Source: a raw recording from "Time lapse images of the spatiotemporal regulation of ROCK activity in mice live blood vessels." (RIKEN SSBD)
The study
Subcutaneous arterioles of living mice were filmed by two-photon microscopy before and after focal laser ablation, a model of vasospasm, using FRET biosensors for ROCK, ERK or PKA, or a calcium sensor; some mice received drugs.

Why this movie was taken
It is one of several calcium recordings in the collection. R-GECO1 and hyBRET-ERK are switched on in smooth muscle (Tagln-Cre); no drug is listed. The "70parcent" in the file name is unexplained. Top: magenta, R-GECO1 (outside muscle possibly tdKeima or autofluorescence); green, reference (hyBRET-ERK plus collagen-like fibres); channel identities are inferred. Bottom: magenta/green ratio relative to baseline, blue 0.5, cyan 1, green 1.5, yellow 2, red 2.5 (higher = more calcium), dimmed where signal is weak. One optical plane, 179 x 89 µm, 145 frames, 1.13 s apart, 0 to 163 s. Frames 1-25 are baseline; 26-45 are black, with ablation inferred in this pause; imaging resumes at frame 46 (51 s). Saved target: 48% across, 50% down the field. Each frame averages two raw frames, smoothed, without motion or focus correction. The ratio is unreliable in burned tissue and flowing blood; small shifts may reflect focus.

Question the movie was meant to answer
Does smooth-muscle calcium or the vessel's shape change after focal laser ablation, and if so where and when?

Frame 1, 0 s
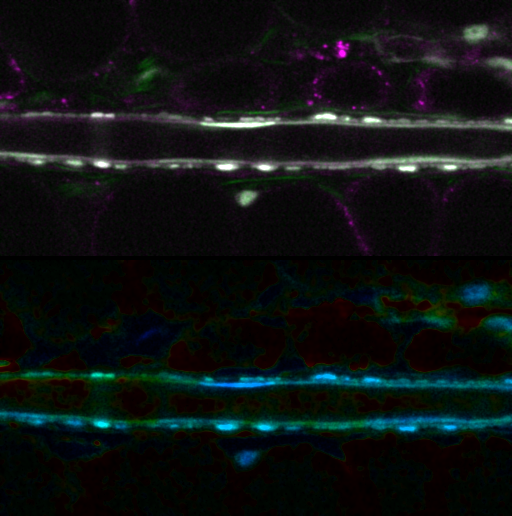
This is a small arteriole running through living subcutaneous fat, cut lengthwise through its lumen. Its smooth muscle cells wrap around the tube, so the plane slices them crosswise and they appear as a single row of beads along each wall. Uneven brightness, present in both channels, probably reflects differing sensor expression more than differing calcium. Inside the beads runs a thin continuous layer, including one long bright cell aligned with the flow. Its position and shape suggest endothelium, but Tagln-Cre should mark muscle, so its identity is uncertain. Collagen-like fibres flank the vessel, and the large dark rounded spaces with speckled rims are probably adipocytes.

In arterioles generally, calcium entering or released inside muscle activates myosin light-chain kinase, while ROCK restrains myosin phosphatase; together they set tone and diameter. The laser will injure one spot, at the luminal face of the wall beside that long cell, testing whether calcium rises locally or spreads and whether the muscle then constricts.

For now the vessel is intact and open, with a lumen of roughly 12 µm and no focal constriction. Muscle R-GECO1 ratios sit near baseline along both walls, slightly higher in a few cells far from the target and lower in the long cell. One frame cannot exclude spontaneous calcium oscillations.

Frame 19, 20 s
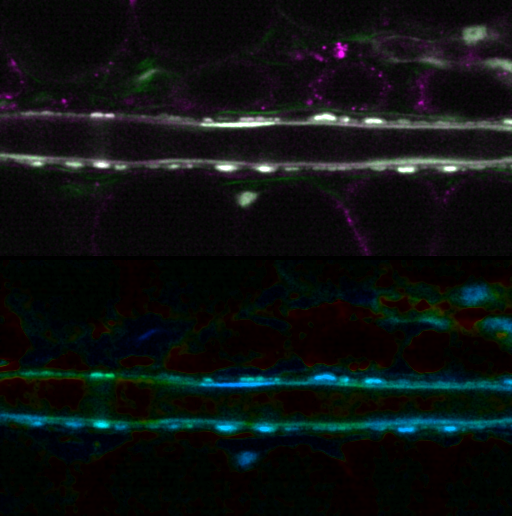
The arteriole is holding a nearly steady resting tone: over these 20 s its muscle shows no clear calcium transient or travelling wave, and each muscle cell keeps nearly the same R-GECO1 ratio. The lumen stays about 12-13 µm wide along most of its length. Just upfield of the target, both walls move inward by 2 µm or less at about 15-17 s and are back by 20 s, while the downfield segment does not change. The ratio there stays flat, so this is either a very small local contraction that the sensor misses or the tube shifting in the plane. In mouse ear arterioles, vasomotion with calcium oscillations was common in awake animals but rarely seen under anaesthesia (PMC4188025), so this quiet is unsurprising if the mouse was anaesthetised. Slower cycles and brief single-cell flashes remain possible.

The same few cells away from the target stay slightly higher, and the long cell stays lower. Such fixed differences probably reflect each cell's mix of the two sensors, or a lasting difference in resting calcium, rather than oscillation. A steady diameter does not mean relaxed muscle: a balance of myosin kinase and phosphatase activity can sustain tone at constant calcium. This quiet baseline would make a sizeable rise or narrowing after ablation easier to attribute to the injury.

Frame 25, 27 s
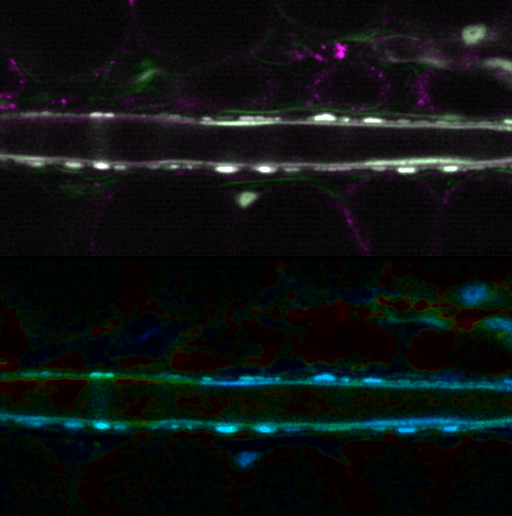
The arteriole ends its uninjured baseline still close to its resting tone: no muscle cell shows a sustained calcium rise. The lumen is about 11-14 µm wide, having drifted roughly 1 µm wider around the target since 20 s while the downfield segment did not change. That drift comes without a ratio change and is far smaller than a strong contraction would produce. One low-ratio strip of the inner lining, on the wall opposite the long cell and downfield of the target, brightens and fades from frame to frame. Its R-GECO1 ratio stays low and the neighbouring muscle does not shorten or bulge, so a thin cell slipping in and out of focus explains this better than calcium signalling.

Near the far end from that strip, a faint band crosses the lumen between bright beads on the two walls. It is probably out-of-focus light from a muscle cell wrapping around the tube, the hoop arrangement that lets shortening narrow the lumen. About 27 s of quiet argues against fast, strong vasomotion here, but cannot exclude slower cycles that might overlap the response to injury.

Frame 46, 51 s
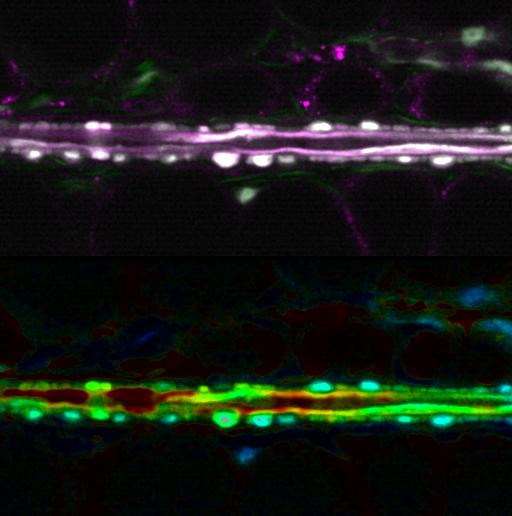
The arteriole has constricted along its whole visible length, and calcium has risen throughout its wall. During the dark pause the lumen narrowed from roughly 12 µm to 4-5 µm at the target, and to 2-4 µm upfield and downfield, so the injured stretch is not the tightest. Muscle cells on both walls grew thicker, as expected when hoop-like cells shorten at constant volume, and the lining became wavy, probably buckled by the shrinking circumference. The long cell at the target is still bright but bent into a ridge. A shift in focus alone would not explain all this, because nearby extravascular cells changed little.

R-GECO1 ratios rose from about 0.9-1.3 to about 1.2-1.8 in most muscle, with the largest rise on the injured wall at and just downfield of the target. They reached about 2 in the lining just downfield, though burned tissue may distort this. Cells outside the vessel stayed low, which argues against a global imaging artefact.

Calcium-driven myosin activation probably started the contraction; ROCK may add to it but is not measured here. The response reaches far beyond the target, suggesting conducted depolarization or released mediators such as ATP. The pause hides its starting point, speed and whether calcium rose before shortening.

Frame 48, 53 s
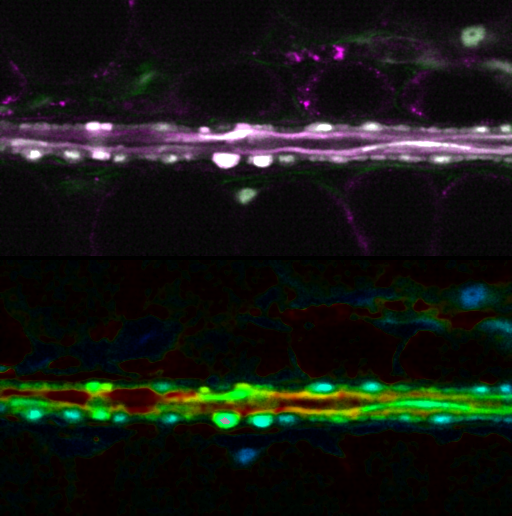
The arteriole holds its constriction and its raised wall calcium over these two seconds, with no new wave leaving the target. Muscle R-GECO1 ratios stay near 1.2 to 1.8 and the lining just downfield of the target stays near 2, so this is a sustained response rather than a brief spike.

The main change is downfield, where the low-ratio lining strip on the wall opposite the target arches inward and narrows the visible channel beside it to about 2-3 µm. Further muscle shortening could crowd and fold the lining inward this way, and the outer muscle rows beside it do move closer by up to about 0.8 µm. Elsewhere the rows barely move, some muscle cells fade while another appears, and a rounded cell outside the vessel now shows a dark centre. The tissue has therefore probably shifted through the focal plane as well, which would also carry the strip toward the apparent midline. I would not count this as clear extra constriction yet.

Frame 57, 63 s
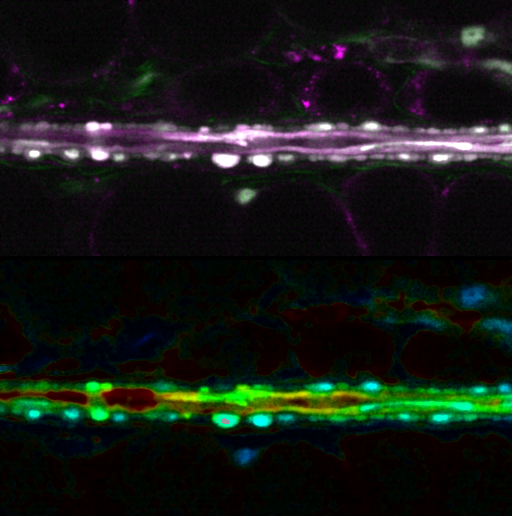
The arteriole stays constricted while the calcium signal in its wall begins to ease. Over these 10 s the R-GECO1 ratio of the lining just downfield of the target slips from about 2.1 to 1.9, and the muscle average falls from about 1.5 to 1.4. Pumps returning calcium to the stores or out of the cell could produce this decline, but thin folds moving through focus or altered tissue near the burn could also contribute.

The muscle does not relax as the ratio falls: the two outer muscle rows stay equally close or draw in by up to half a micron or so, and the dark channel downfield becomes narrower and hazier. In other smooth muscle, ROCK-inhibited myosin phosphatase or slowly detaching cross-bridges can sustain force as calcium falls. That may apply here, but calcium is still raised.

At the target, a small round body buds from the long cell into the lumen at about 58 s and enlarges to roughly 2 µm by 63 s, probably a bleb of injured membrane. Downfield, the lining strip on the opposite wall stays arched inward, fitting folding or slow drift. Muscle beads beside it change in brightness, so some focal shift remains likely, and I would not call the lumen closed.

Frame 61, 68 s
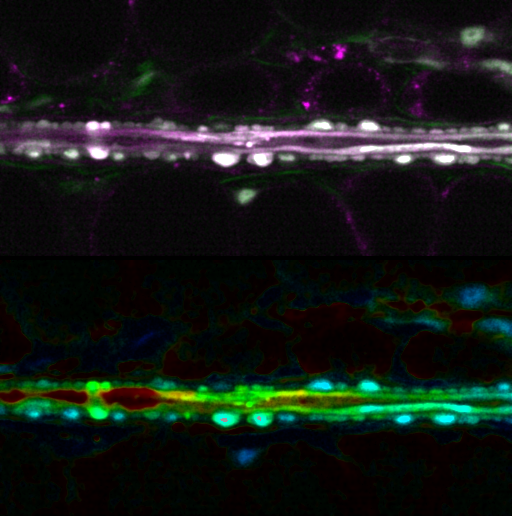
The long cell at the injury is breaking up while the arteriole stays constricted and wall calcium keeps easing. From about 65 s the long cell's smooth ridge turns granular and loses signal in both sensor channels, and the bud beside it rounds off into a bright body in the lumen. The lining strip and the downfield lining keep their brightness, so general bleaching does not explain this; membrane rupture and leakage of an injured cell fits, though focus may contribute.

The muscle's average R-GECO1 ratio slips from about 1.4 to 1.35, and the downfield lining beside the target stays higher, near 1.8. Calcium clearance lagging near the injury would give this pattern, but so could altered tissue near the burn.

Downfield, the lining strip on the opposite wall sinks back about 1 µm toward its wall and a dark channel reappears. The outer muscle rows move apart there by at most 0.4 µm, so any relaxation is only beginning. Over the same seconds some muscle cells brighten, another fades and collagen-like fibres sharpen along the wall, so the tissue is again shifting through focus.

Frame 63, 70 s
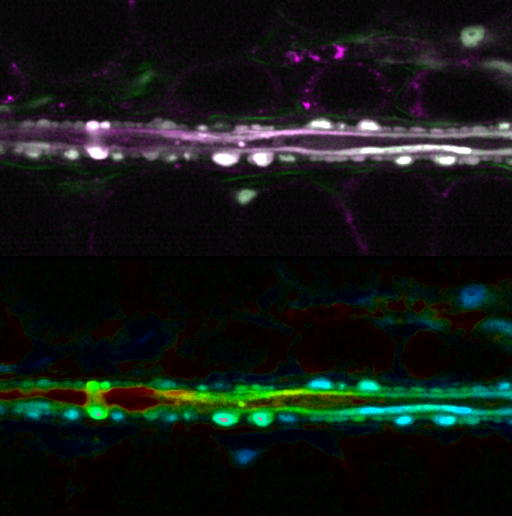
The arteriole begins to reopen downfield of the target. Over about 2 s the downfield muscle rows separate by about 0.6-1 µm, both moving outward, while the rows at the target stay put and those upfield part by about 0.5 µm. The lining strip on the opposite wall flattens outward and a clearer channel opens. A cell process outside the vessel fades and a rounded cell's dark centre sharpens, so the plane has shifted a little, but opposite movement of the two walls fits real widening. The muscle's R-GECO1 ratio has fallen to about 1.3, so nearly half of its rise is gone; falling calcium probably lets force decline, with blood pressure re-expanding the lumen. Recovery remains uneven, because the lining just downfield of the target stays near 1.8. There is no new wave.

At the target, the long cell's ridge keeps losing signal and its fine texture fades. The round body from the injury has drifted about 3 µm upfield since 68 s, which hints that blood in this tight segment is nearly stationary.

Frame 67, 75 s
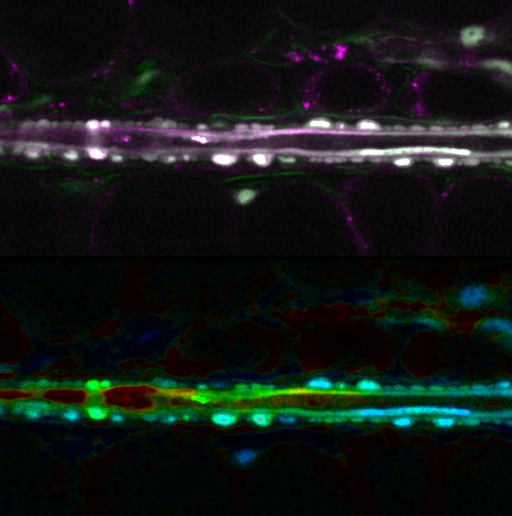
The arteriole keeps loosening away from the injury while the target stays tight. Over these 5 s the muscle rows separate by about 0.7-1.2 µm downfield and about 1 µm just upfield, mostly by 72 s downfield, but by only 0.2 µm at the target. Muscle R-GECO1 ratios ease slightly, to about 1.27, and the lining just downfield of the target remains near 1.8.

Inside the vessel, the injured long cell sheds bright bodies. A pair of them lies beside the target at 72 s. At 73 s a similar pair sits in the crowded lining about 15 µm upfield and stays there. It carries both sensors and is probably the same pair, a fragment of the injured cell pushed backward through a nearly stalled lumen, though a fold entering focus cannot be excluded. Farther upfield, an R-GECO1-channel speck stays within about 1 µm in the lumen from 71 s, perhaps a blood cell or debris. Free blood flow would sweep both away at once, so the constriction has probably slowed flow here almost to a stop.

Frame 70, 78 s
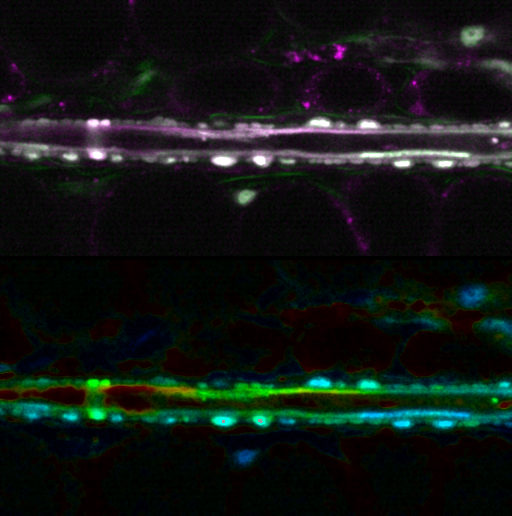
Forward blood flow resumes through the arteriole and clears the debris lodged at the injury. The paired body holds its place in the crowded lining to 76 s. At 77 s it appears both just downfield of that place and about 37 µm farther on, and the upfield speck moves about 6 µm the same way; by 78 s a bright body is near the downfield end and the speck is gone. If the two positions at 77 s are one pair caught twice by frame averaging, it moves at roughly 65 µm/s, slow by usual arteriolar standards. Mobile material swept downfield makes a fixed fold less likely.

The vessel was already loosening, and it continues: the muscle rows separate by about 0.5 µm at the target and by about 1-1.5 µm over most of the rest, opening a darker passage past the target. A wider channel probably let flow restart, and returning pressure or loss of the partial blockage may now help push the wall outward, though focus may contribute. Muscle R-GECO1 ratios barely change over these 3 s, and the vessel remains constricted.

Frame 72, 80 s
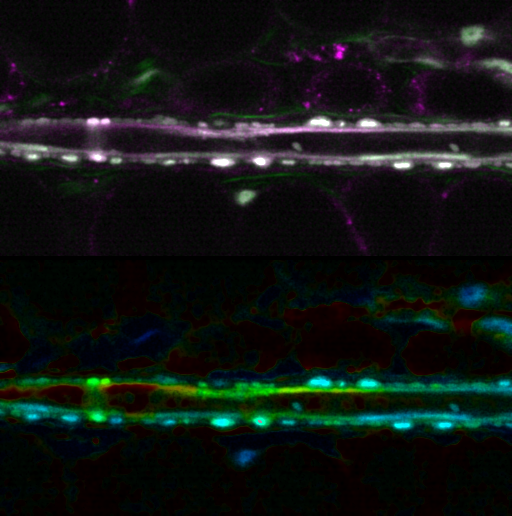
The arteriole widens further as flow picks up past the injury. Downfield of the target, the channel grows by about 1-1.5 µm and the muscle rows separate by roughly 1 µm, mostly between 79 and 80 s. The muscle R-GECO1 ratio is nearly unchanged at about 1.25, with more than half of its rise already gone, and the lining at the target stays near 1.5. Force that lags behind the earlier calcium decline, with returning pressure stretching the wall, therefore fits better than a fresh calcium drop. The lining strip dims while a process outside sharpens, so focus probably contributes.

The lumen now holds two faint, similarly tilted oval bodies about 55 µm apart. They are probably one body caught twice by frame averaging, implying about 100 µm/s if the two raw frames are evenly spaced, faster than my earlier estimate. Two separate bodies remain possible. A small spot at the former blockage vanishes by 80 s, but I cannot link it to them. The ovals carry sensor signal, so they could be fragments of labelled wall cells or labelled white blood cells: in other mice an SM22α (Tagln) Cre also marks roughly a quarter or more of blood neutrophils and monocytes (PMC9263136).

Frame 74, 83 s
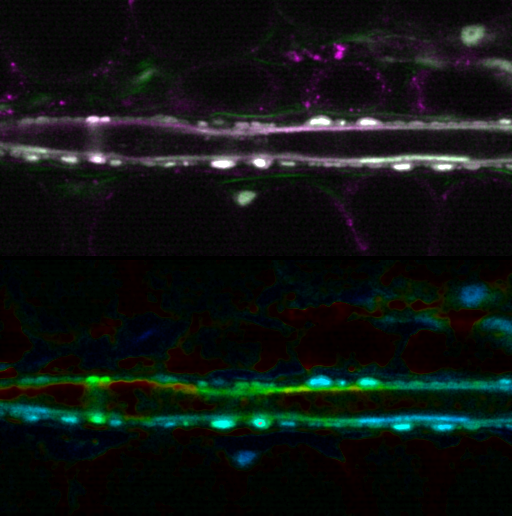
The arteriole keeps reopening, with both walls moving outward over these 3 s. The muscle rows separate by about another 1 µm in most places and by about 1.5 µm just upfield of the target, where the channel reaches about 11 µm against roughly 13-14 µm before injury. The target lags: its inner layer still bows into a lumen of about 7-8 µm, perhaps because injured wall is swollen, stiff or still contracted. Opposite movement of the two walls argues against simple sideways drift, though a process outside fades and a rounded cell's dark centre sharpens, so focus still contributes.

The lining strip on the opposite wall is back near its resting R-GECO1 ratio, just below 1. Muscle still averages about 1.2, and the lining just downfield of the target about 1.6. Widening therefore outpaces visible calcium recovery. Blood pressure probably distends muscle whose force is falling after the earlier calcium decline; neither pressure nor myosin phosphatase activity is measured.

The oval bodies are gone by 82 s and none follows, consistent with washout downfield.

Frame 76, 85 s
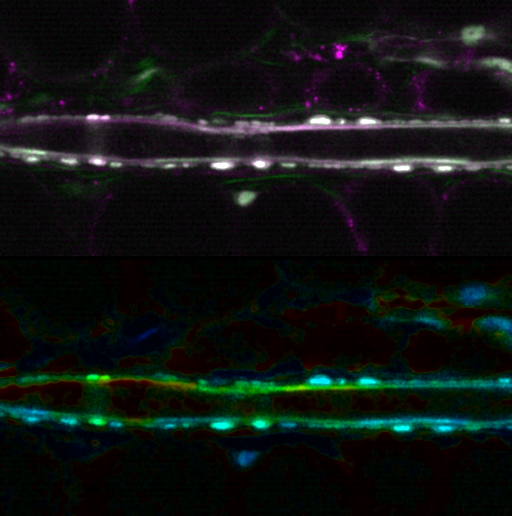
The arteriole keeps dilating, and the injured segment now opens too. Between 83 and 85 s the muscle rows separate by roughly 0.6-1.1 µm, and the lumen gains about 1-2 µm almost everywhere, including about 1.3-1.5 µm at the target. Just upfield the lumen is about 12 µm, close to its resting width, while the target stays among the narrowest stretches at roughly 9 µm, with its lining still bowed inward. Because that bow moves outward with the rest, the wall there is not rigidly fixed, although it could still be swollen, stiffer or more contracted.

Several muscle cells look flatter in cross-section, as expected when hoop-shaped cells lengthen at constant volume. This supports true widening, even though the lining strip dims and a process outside sharpens, so focus also shifts.

Muscle R-GECO1 ratios average about 1.2 and the lining just downfield of the target about 1.6, both little changed over these 2 s. The muscle is probably yielding to pressure as force from the earlier calcium rise decays, without a further large calcium drop.

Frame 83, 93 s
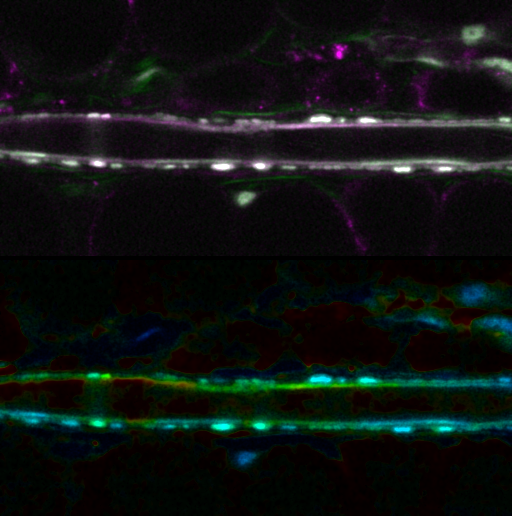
The arteriole's dilation is slowing toward a pause: its muscle rows separate by only about 0.5-1.3 µm over these 8 s, less than half the earlier pace, with most of the gain before about 91 s. The target opens to roughly 10-11 µm but remains the narrowest stretch, its wall still bowed inward. Cells outside the vessel change little, so focus explains less of this widening than before. As muscle force falls, the passive wall probably takes up more of the pressure load.

The R-GECO1 ratio in the lining just downfield of the target eases toward 1.5, while muscle averages just under 1.2, still above its resting level. Slow calcium clearance after injury fits, though burn or bleaching could contribute.

A faint, textured mass appears against the target lining at 86 s and spreads across the lumen by 88 s. It then moves about 20 µm downfield by 90 s and is gone by 92 s. Its start at the injured wall suggests a loose platelet clump that grew there and broke away, although injured-wall debris is also possible.

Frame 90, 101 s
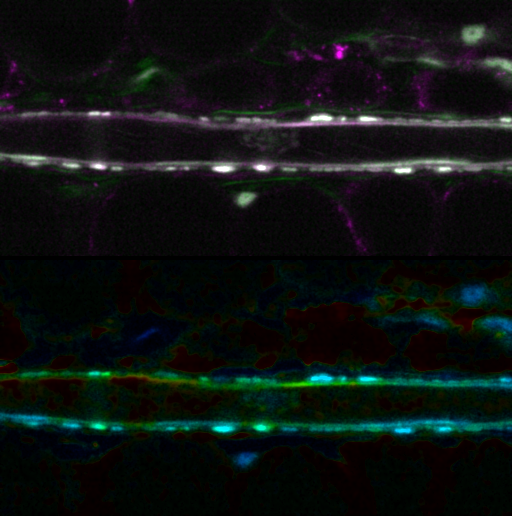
The injured wall is seeding another textured mass, probably a platelet thrombus, as the arteriole regains its resting width. A small tuft hangs from the target lining at 95 s, spreads into the lumen by 97-98 s, and by 101 s is about 20 µm long and fills much of the channel's width. Its upfield edge barely moves while its downfield edge advances, as expected of a clump anchored at the injury and drawn out by flow. This supports the mass at 86-90 s having been a first thrombus that broke away.

The lining's inward bow thins and retreats as the mass grows, so peeling wall cells may contribute. Why the mass carries sensor-channel signal is unclear: labelled cells, autofluorescence or blood-lineage Cre activity are possible, since SM22α (Tagln) Cre has been reported in platelets and myeloid cells (PMC9263136).

After a pause to about 96 s, dilation resumes: the muscle rows separate by about 1-1.5 µm upfield and at the target but hardly at all at the downfield end, leaving the lumen at about 12-14 µm. Muscle R-GECO1 ratios average 1.15-1.2, with the lining downfield still near 1.5. The clot therefore grows without evident renewed muscle calcium or constriction.

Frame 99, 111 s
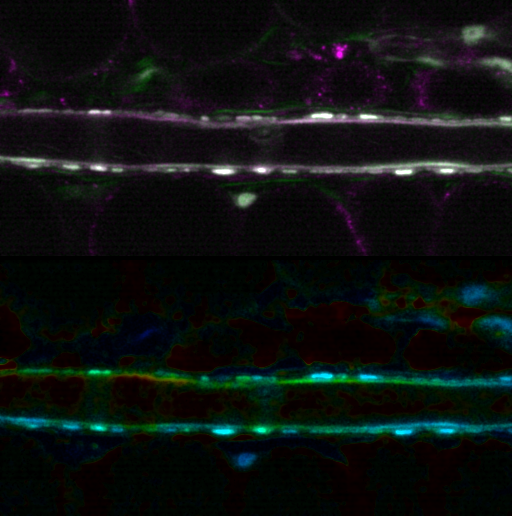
The injured wall sheds its textured mass and starts another, which fits a platelet thrombus that repeatedly grows, breaks away and reseeds. The mass loosens and stretches downfield by 102 s and is gone by 103 s. A new tuft appears at nearly the same place on the target lining by 106 s and reaches almost halfway across the lumen by 111 s. This is the second such loss, or the third growth if the 86-90 s mass was the first. Flow drag probably pulls away weakly bound platelets while the lesion keeps recruiting more. Return to one site argues against simple drifting debris, although a flap moving through focus remains possible.

The arteriole now dilates past its resting size: the muscle rows separate by about another 1-1.5 µm, leaving the lumen about 15 µm wide along most of the field and 13 µm at the downfield end, roughly 2 µm above its resting width in each place. The muscle R-GECO1 ratio, about 1.13, is still slightly above its resting level, and the downfield lining eases slightly, so regrowth triggers no visible new calcium rise or constriction, and the overshoot is not explained by calcium falling below rest.

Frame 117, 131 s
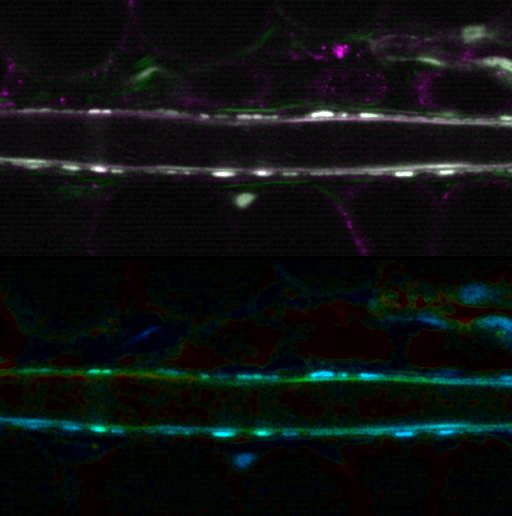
The arteriole keeps dilating, further past its resting size, while the injured wall sheds its clot three times and ends nearly clear. The probable platelet mass enlarges to 114 s. At 115 s it is caught tearing away as an oblique streamer about 30 µm long, and it is gone by 116 s. A tuft regrows from the same site by 119-121 s, fills much of the channel's width by 125 s and is gone by 127 s. A small tuft at 128-130 s leaves only a nub at 131 s. The larger losses since the first mass come roughly 11-13 s apart, fitting repeated platelet recruitment and removal by flow. Whether the lesion has stopped seeding is still unclear.

The muscle rows separate by up to about 1.3 µm more. The lumen reaches roughly 15-17 µm, and the target's inward bow almost flattens, so the injured segment is no longer the obvious bottleneck. The muscle R-GECO1 ratio eases to about 1.07, not below its resting level, so lower calcium alone does not explain the overshoot. Myosin phosphatase activity may have risen, perhaps through flow-induced nitric oxide, although a bleaching- or injury-biased ratio could hide calcium recovery.

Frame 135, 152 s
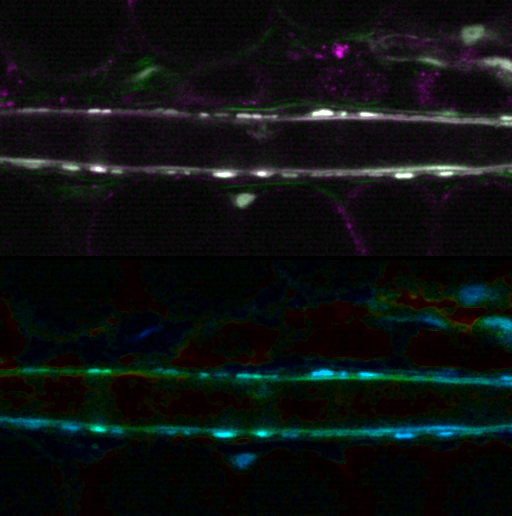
The injured wall is still seeding clot, but apparently more slowly, while the arteriole's dilation nears a plateau. A faint tuft at the target lining at 138-140 s is gone by 141 s, when a small oblique body lies in the lumen about 40 µm downfield. It may be a shed fragment, but the link is unproven. The lining looks nearly clear at 145 s. A tuft returns to the same site by 148 s and by 152 s is roughly 10 µm long, reaching almost halfway across the lumen.

So the near-clearing at 131 s was a pause. This smaller, delayed regrowth could reflect weaker platelet recruitment or faster flow stripping platelets away.

The muscle rows separate by up to about 1 µm downfield, less at the target and barely upfield, leaving the lumen about 15-18 µm wide. The muscle R-GECO1 ratio, about 1.05, is close to its resting level and slips slightly in some downfield cells, so clot regrowth still brings no visible calcium rise or renewed constriction.

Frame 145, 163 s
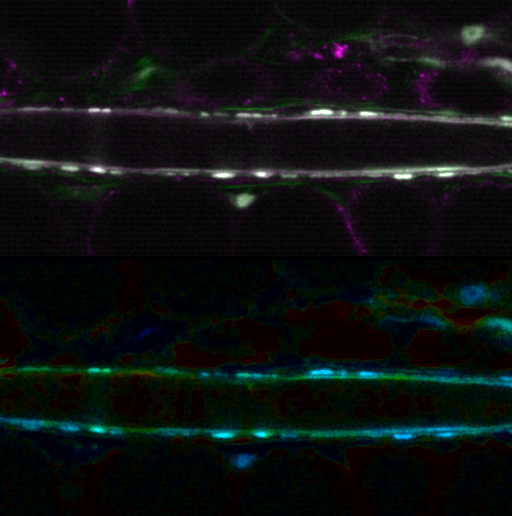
The lesion completes another growth-and-shedding cycle while the arteriole settles close to its dilated plateau. The tuft at the target enlarges to 155 s, reaching roughly two-thirds across the lumen, and is gone by 157 s; by 163 s only a nub of 2-3 µm projects from the lining there, perhaps a new seed or an exposed wall flap. The tuft's further growth corrects my reading of a smaller regrowth, and about 15 s between recent losses suggests only modest slowing. A large clump vanishing this quickly fits a weakly anchored platelet mass torn away by flow.

The muscle rows separate by only about 0.5 µm, and the muscle R-GECO1 ratio stays near 1.04 without a new rise, so shedding does not restart constriction.

The movie therefore shows widespread constriction with raised wall calcium by 51 s, the calcium rise being largest on the injured wall, then dilation past the resting diameter from about 105 s. Muscle calcium eases throughout but never falls clearly below its resting level. That separation suggests altered calcium sensitivity or flow-driven dilation, but ROCK, phosphatase and nitric oxide were not measured.

